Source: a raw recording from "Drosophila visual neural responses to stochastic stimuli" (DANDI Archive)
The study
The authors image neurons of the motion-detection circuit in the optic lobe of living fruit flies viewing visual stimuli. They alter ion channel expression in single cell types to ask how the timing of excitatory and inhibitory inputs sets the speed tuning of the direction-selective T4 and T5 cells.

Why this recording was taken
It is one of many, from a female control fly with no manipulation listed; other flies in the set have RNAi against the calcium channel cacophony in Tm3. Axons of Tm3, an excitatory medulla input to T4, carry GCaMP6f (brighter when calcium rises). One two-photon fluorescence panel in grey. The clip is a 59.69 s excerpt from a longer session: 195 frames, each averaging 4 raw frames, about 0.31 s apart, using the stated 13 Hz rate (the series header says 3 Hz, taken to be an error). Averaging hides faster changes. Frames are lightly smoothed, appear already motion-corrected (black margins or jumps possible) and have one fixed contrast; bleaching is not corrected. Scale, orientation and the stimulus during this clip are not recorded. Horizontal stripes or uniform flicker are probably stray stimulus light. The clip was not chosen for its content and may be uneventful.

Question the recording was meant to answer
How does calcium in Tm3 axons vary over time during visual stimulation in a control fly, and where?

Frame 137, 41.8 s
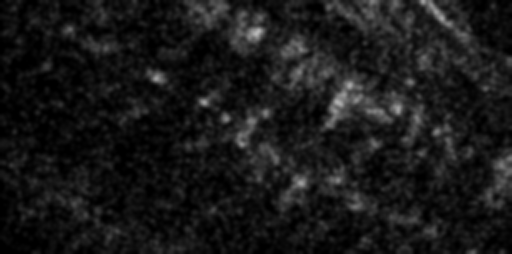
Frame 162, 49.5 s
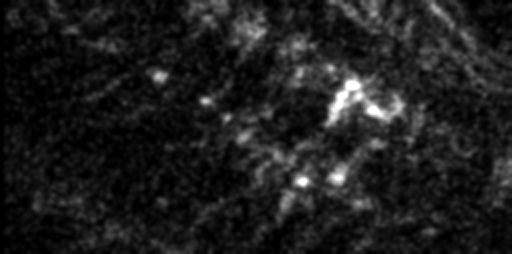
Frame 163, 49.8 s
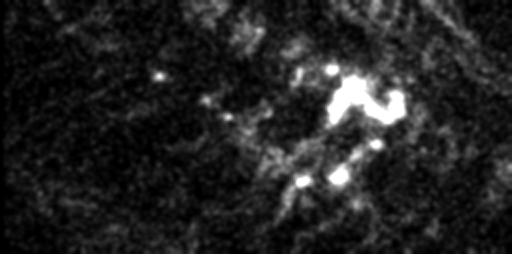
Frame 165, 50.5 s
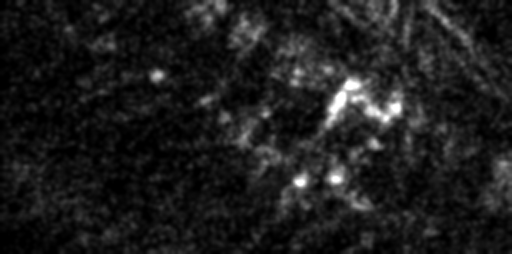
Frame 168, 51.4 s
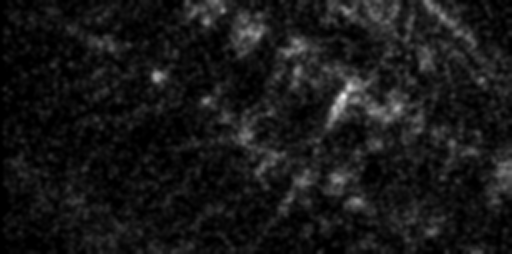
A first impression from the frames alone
The largest surge is regional and follows the longest quiet stretch. Seen: after about 6 s of dim, nearly flat signal (about 42 to 48.3 s), the arch and cluster jump at 49.5 s and clip the display at 49.8 s, well above any other event. The chain and rounded patch gain little. The surge takes about 1.6 s to clear mostly, against about 0.6 s for the brief surges. Inference: the size may reflect recovery from adaptation or synaptic depression during weak drive, a very strong local stimulus, or GCaMP's steep calcium dependence magnifying a moderate rise. Focus alone explains it poorly because neighbouring structures do not share it.

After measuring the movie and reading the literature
Big local calcium surge, not tied to quiet
In one patch of a fly's visual brain some nerve endings briefly glowed far brighter than at any other moment in a minute-long film, but other patches and two other flies showed comparable local bursts, and most of those did not follow an unusually quiet spell.

What cannot be tested comes first: the stimulus, the fly's behaviour and the rest of the session are missing, so no cause can be shown.

Tm3 neurons are a pathway from L1 to the T4 motion detectors. In this control fly, 5 of the 6 structures named reach their highest calcium signal of the minute at frame 163. The arch, its side cluster, the right bouton and the neurite leading to a swelling gain 2.3 to 3.2 fold, against 1.05 to 1.64 at other times. Clipping makes three of these values lower bounds. More than half of the field's gain lies in this patch, and registration and surroundings are steady, so movement or refocusing is unlikely. Averaging could only blunt the peak; the choice of a one-minute excerpt could make it look unique.

The left bouton did not exceed its earlier best, and a dot above the arch was brighter at frame 29, during activity. Once scaled, the slow clearing resembles the event at frame 30, though it is slower than at frames 42 and 47. The lull is real: about 13 s, the longest for arch, cluster and swelling, with only its second half truly flat.

Does the lull explain the surge? With frame 163 removed, none of 5 structures shows a significant relation between amplitude and quiet time, although few events make this a weak test. The chain and upper cluster were as quiet and rose only about 0.5; another lull ended in ordinary responses. Across six movies I counted 7 surges that were regional records over at least 100 points, from 3 flies. Only this one followed lowest-decile activity; two more followed activity near the 20th percentile. In both other controls the biggest events did tend to follow lower activity than in reversed or surrogate data. That hint favours recovery and keeps it alive, at about 12%.

Is it exceptional? By covered points it is the largest in its movie (305, against 242 and 169), and the neurite's ratio of 3.04 to its next event is the highest of 17 regions. Yet another control has a surge of 351 points. Three of the five other movies had none of this size. Such surges are therefore recurrent but not universal.

The best account, by inference, is strong local drive, perhaps magnified by the indicator. Local responses of medulla neurons to random bars are established (PMC8371135), leaving only another example here. The source paper could not be opened, and its record mentions no such event. The decisive test is to predict the full-rate, unclipped session from the stimulus and ask whether the prediction falls short after lulls.

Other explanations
1. Recovery from adaptation or synaptic depression during the lull (about 12%). Decisive tests not possible here: stimulus alignment, paired steps, whole session. For: the surge follows the longest low period of 3 structures; arch amplitude follows quiet time with this event in (rho 0.56, p 0.046); in 2 of 2 other controls the biggest events follow lower means than in reversed time (percentile 0.27 against 0.58; 0.24 against 0.42) and than in surrogates (0.43; 0.34). Against: with frame 163 removed, 0 of 5 structures show a significant relation to quiet time (arch 0.44, p 0.15; cluster -0.39; right bouton 0.29; left bouton -0.04; swelling -0.03), and cluster amplitude rises with previous activity (rho 0.64, p 0.045). These tests have only 6-12 events each, so little power. In the main movie biggest events follow a median 64th-percentile mean (surrogates 60th); the lull of frames 168-188 ended in peaks of 0.6-1.1. 1 of 7 regional record events follows lowest-decile activity. Such a long lull occurs once, so this single case is neither proved nor excluded.
2. Indicator nonlinearity alone on a moderate rise (about 8%). For: excess differs strongly between structures taking part. Against: the left bouton takes part without excess. Not testable without calibration.
3. Spontaneous or state-driven burst (about 4%). Against: a state change should be broad, and right-hand and upper fibres did not rise. Not testable without stimulus or behaviour.
4. Focus, motion, stray light or display artefact (about 1%). Against: stable registration, unchanged neighbours, two-frame rise and five-frame fall. Depth was not measured directly.

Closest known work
Nearest opened: PMC8371135 (opened in part), on inputs to T5: local receptive fields of medulla neurons measured by calcium imaging with ternary noise of 5-degree bars updated every 100 ms. Same: local responses of columnar inputs to random stimuli. Differs: passages read concern Tm9, and no single-event or quiet-time analysis was found. What is left as new: only one more example, in Tm3 axons, with no mechanism shown.
PMC13211874 (opened in part): C2/C3 feedback neurons, noise receptive fields of single-cell regions; averaged filters.
PMC2628722 (opened in part): gain changes over seconds of naturalistic stimulation in photoreceptors and LMCs. Differs: voltage, lamina, and in wild-type LMCs sensitivity grows during stimulation, not after silence.
PMC5435463 (opened in part): T4 connectome; anatomy of Tm3 input only.
PMC3226658 (not opened; abstract opening): adaptation of calcium responses in Drosophila olfactory axon terminals; other sense.

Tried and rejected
Fixed-region traces and event maps. Amplitude against quiet time in five structures with and without frame 163. The same in 25 automatic spots in each of six movies: median rho of amplitude with gap -0.07 to 0.18. Activity after the quietest 20 frames looked raised in 4 of 5 other movies (0.70-0.83), but surrogates give 0.70-0.77 in those four, because the quietest window tends to end just before an event; only rec_15982632 exceeds its surrogate (0.83 against 0.73). Neither this nor the tendency in the two other controls was tested for significance, because spots in one movie share events. Regional record events were counted with one threshold (1.4) and one size limit (100 points), chosen by me. The measure finds the visible events of the main movie and of rec_15982632. Clipping lowers ratios by an unknown amount. Controls and RNAi flies were not compared in strength, since brightness and focus differ.

